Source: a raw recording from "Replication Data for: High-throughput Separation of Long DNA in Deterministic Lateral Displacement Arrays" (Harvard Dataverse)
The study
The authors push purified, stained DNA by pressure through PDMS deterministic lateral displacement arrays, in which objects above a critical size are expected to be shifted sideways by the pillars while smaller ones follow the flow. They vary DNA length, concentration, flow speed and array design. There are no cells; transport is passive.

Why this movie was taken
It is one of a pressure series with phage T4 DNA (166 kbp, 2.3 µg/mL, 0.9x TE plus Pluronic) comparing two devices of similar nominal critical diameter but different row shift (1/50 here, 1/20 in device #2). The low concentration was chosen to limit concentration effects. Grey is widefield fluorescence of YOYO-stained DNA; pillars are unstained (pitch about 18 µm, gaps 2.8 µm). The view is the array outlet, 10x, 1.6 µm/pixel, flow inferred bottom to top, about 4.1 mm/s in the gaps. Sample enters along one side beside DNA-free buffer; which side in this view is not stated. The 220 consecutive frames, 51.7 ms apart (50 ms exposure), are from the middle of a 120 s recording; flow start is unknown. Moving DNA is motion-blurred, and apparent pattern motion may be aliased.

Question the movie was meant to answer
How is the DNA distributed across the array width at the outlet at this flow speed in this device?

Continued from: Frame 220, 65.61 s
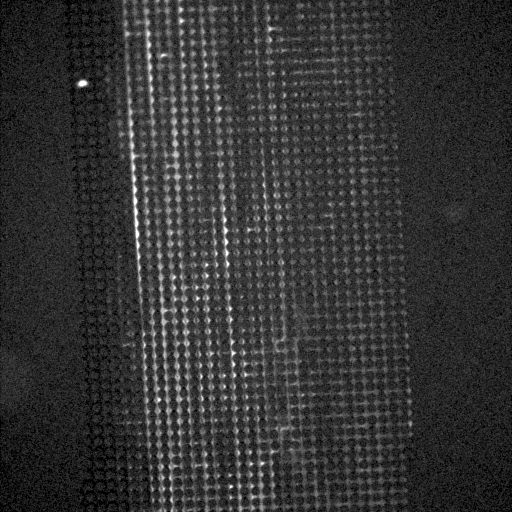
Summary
Pressure carries T4 DNA passively through the pillars. Molecules that behave as larger than the critical size should follow the tilted columns, while smaller ones follow the flow. The left wall runs parallel to the columns but steps by one column within this view, as the 1/50 shift requires, so most lateral position was set upstream by sorting, entry position or both.

Throughout 54.28–65.61 s, DNA was richest from an edge about five columns inside that wall to about eight columns inward, with a fainter tail to the right side. In these lanes DNA moved at about 3 mm/s and crossed the view in just under 0.3 s; outside the edge and toward the right it was slower, about 1–2 mm/s. The edge lane was strong for over a second until 55.6 s, faded (56.25 s), recovered (56.56 s), broke (58.00, 59.40, 62.82 s), nearly emptied (60.59 s) and was strong again at about 63.8–64.6 s. Its inner neighbour outshone it at 56.2–56.55 and 63.2–63.7 s. The column just outside filled briefly near 57.5 and 61.1 s but never overtook it. Neighbouring lanes rose and fell independently, so the visible multi-column groups may be chance coincidences. Sideways crossings relit at fixed sites. There was no lasting drift.

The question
DNA is spread unevenly across the outlet: nearly absent beside the left wall, strongest in one edge column, high for about eight more, and weaker toward the right. Averaged over time, the edge column and the eight inside it hold about half of the signal, the columns outside the edge about 4%, the next six columns inward about a quarter, and the right-hand ten about a quarter. These shares stay within about two percentage points in each quarter of the movie. They measure brightness, so slow or out-of-focus DNA counts more than its share of the flow.

The movie only partly shows sorting. Lanes keeping to tilted columns fit bumping, but inner lanes persist, so displacement is probably incomplete or the entry stream wide. Recordings of the same device at lower pressure help: the share outside this edge rises to about 9% at 200, 24% at 50 and 47% at 10 mbar, where DNA sits near the left wall. DNA is thus least collected at the wall at this speed. The inlet and entry side are not shown, so this cannot be turned into a displacement.

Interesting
1. The edge lane's supply comes in bright stretches of a few hundred micrometres and in strong periods lasting 0.7–1.2 s, equivalent to 2–3 mm of DNA (about 54.5–55.7 and 63.8–64.6 s). Whole-stream waves are unlikely because the lanes are uncorrelated; such waves are known from DNA at about four times its overlap concentration [PMC10893274], far more concentrated than this sample. Uneven feeding of single columns upstream, or clumps for the shorter stretches, could explain it. The trains are clear; their cause is not. Imaging the inlet and outlet together would help.

2. Crossings recur on fixed rows, and the same places are bright at 200 mbar in this device, so I am now confident that the sites belong to the array. Some DNA near them and in the outer strip moves at only 1–2 mm/s, and leaked packets slow, stop for about 0.1 s and move on (58.6, 59.40 s), so brief holding also occurs. Damaged or fouled pillars could do both. Imaging the pillars and tracking beads would test this.

3. Toward the right, DNA outlines rows rather than columns (54.28, 59.92 s). Permanent adsorption is unlikely: the row signal fluctuates and loses its memory within about 0.1 s, and it weakens at 200 mbar and vanishes at 50 and 10 mbar. DNA lingering in the slow spaces between successive pillars, or crossing sideways, fits better. In concentrated DNA, paired vortices there accumulate and shed molecules [PMC10893274]; whether that happens here is a guess. Fast single-molecule imaging would show it.

